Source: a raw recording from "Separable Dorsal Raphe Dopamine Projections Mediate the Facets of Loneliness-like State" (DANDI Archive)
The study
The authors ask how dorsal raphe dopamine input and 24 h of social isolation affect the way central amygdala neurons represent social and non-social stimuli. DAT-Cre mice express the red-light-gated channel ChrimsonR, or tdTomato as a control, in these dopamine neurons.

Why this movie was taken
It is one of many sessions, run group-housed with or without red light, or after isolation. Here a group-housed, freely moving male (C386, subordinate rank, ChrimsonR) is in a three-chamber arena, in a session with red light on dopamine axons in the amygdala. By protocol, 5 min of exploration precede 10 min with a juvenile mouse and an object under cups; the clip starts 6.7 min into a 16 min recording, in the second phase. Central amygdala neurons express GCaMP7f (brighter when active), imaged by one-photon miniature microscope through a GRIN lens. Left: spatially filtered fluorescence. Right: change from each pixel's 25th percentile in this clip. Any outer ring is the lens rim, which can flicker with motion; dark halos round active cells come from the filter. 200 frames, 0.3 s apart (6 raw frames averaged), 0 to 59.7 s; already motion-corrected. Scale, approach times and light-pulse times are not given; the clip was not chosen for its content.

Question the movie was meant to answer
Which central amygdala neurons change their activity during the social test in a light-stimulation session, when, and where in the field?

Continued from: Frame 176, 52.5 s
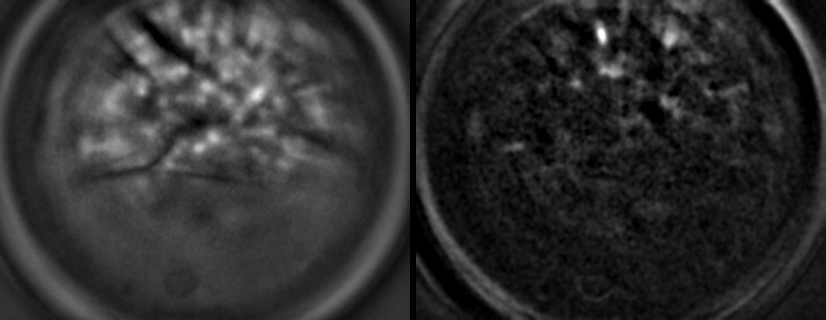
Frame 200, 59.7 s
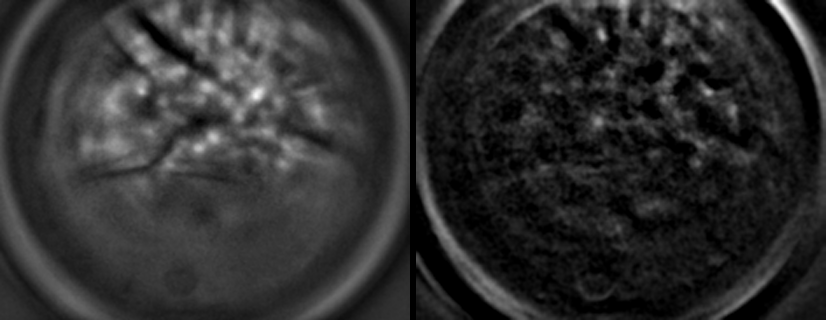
The active central amygdala neurons near the lens edge are tapering, not silent. The cell recruited around 50 s declines smoothly from its 52.5 s peak and still holds a little over half of it at 59.7 s, far slower than GCaMP7f clears after firing stops, so its spiking is probably slowing. The vessel-edge source falls by a similar or larger fraction, and the cell beyond it from the vessel weakens too. The recruited cell's neighbour fluctuates strongly with tissue movement, including the drop near 57.3–58.2 s, so its decline is less sure. The spot at the lower vessel's outer end fades gradually and is weak by the end.

The isolated cell toward the lower vessel, active at 20–28 s, rises again from about 55 s to a peak near 57.9 s and remains raised, probably a second bout. The adjacent vessel darkens by 59.7 s as tissue shifts, but the rise began seconds earlier.

The clearest dark patches beside the third neuron sit exactly on the persistent neuron and its upper partner. Their fluorescence has returned to, or fallen below, its level at the start of the clip, so the patches mark neurons that have gone quiet, not displacement; whether synaptic inhibition or lost excitation silenced them cannot be told.

The clip ends with staggered local bouts and no field-wide surge; without pulse or approach times, a weaker or slower light or social effect cannot be excluded.

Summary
Central amygdala neurons, mostly GABAergic, inhibit one another and shape defensive and appetitive output; dopamine axons can modulate them, and in slices they also release glutamate onto most recorded central amygdala cells [PMC4752823]. Here, activity moved among small local groups in one half of the field, and several cells fired in repeated bouts. One clustered neuron rose at 0.9 s and stayed high to about 17 s, joined by an upper partner from 9.6 s; both waned by 24 s. A pair near the thick upper vessel rose from 1.5 s and decayed slowly from 9 s. A different source at the vessel's edge was raised around 18–33 s, with the third neuron (about 18–41 s) and an isolated cell (20–28 s). Around 30 s, a cell across the vessel and two sources by the lower vessel came up within about 1.5 s. The persistent neuron and its upper partner then fired together again (33–38 s, the partner to 41 s), and most of this group quieted by 41–42 s. The lower-vessel source had its main burst at 37–43 s, and cells along and across the upper vessel followed (46–57 s), tapering but not silent at the end. Overlapping bouts suggest some shared excitation, while other onsets and offsets are staggered; mutual inhibition was not demonstrated.

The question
The movie answers this partly. The best-supported changes are in the persistent neuron (0.9–17 s; again 29–38 s), its upper partner across the vessel (9.6–20 s; 33–41 s), the third neuron beside them (18–41 s, then about half), the early pair (1.5–15 s), the cell across the upper vessel (29.4–38 s), the outer lower-vessel spot (from 30 s), the lower-vessel source (peak 38 s) and the neuron near the lens edge (from 50 s). Residual tissue displacement was under about half a display pixel in the cell-rich areas, too little to create these signals, although it and focus changes jitter them. Late dark patches mark the persistent neuron and its partner back at or below their starting level. No field-wide surge appeared: at most about a quarter of sources rose within 1.5 s, near 30 s, no more than independent cells would do by chance, and a light-off session from another mouse showed at least as much clustering. Without pulse times, approach times or a matched control, none of these changes can be assigned to light, juvenile or object. In other work, blue imaging light alone also depolarized ChrimsonR neurons [PMC6066578], so even unlit periods may not be a clean baseline.

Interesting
1. The persistent neuron and its upper partner, about three cell widths apart on opposite sides of a vessel, shared two bouts (about 10–20 s and 33–38 s) and were both quiet by 50 s. They may form an ensemble with common input, tied to a repeated behaviour. Fairly sure of both bouts; unsure of coupling, because two overlapping bouts in one minute can occur by chance. Test: correlate extracted traces over the whole session and align them to tracked behaviour.

2. The early pair rose and fell together at 1.5–15 s, yet from 46.5 s only one member fired again. Neighbouring cells can therefore share a drive at one time and separate at another, which spilled light cannot explain. Moderately sure. Test: demix the cells, compare their correlation with distance-matched pairs, and confirm with two-photon imaging.

3. The upper vessel turned dark (30.0, 37.5 s) and bright (18.6, 32.4, 51.6 s) across its width, with little sideways offset and only partial agreement with lens-rim shifts. Focus changes during movement or changing blood volume could cause this, and it altered the apparent brightness of the cell at the vessel's edge. Unsure which. Test: add head accelerometry, a calcium-insensitive fluorophore and direct measurement of vessel diameter.

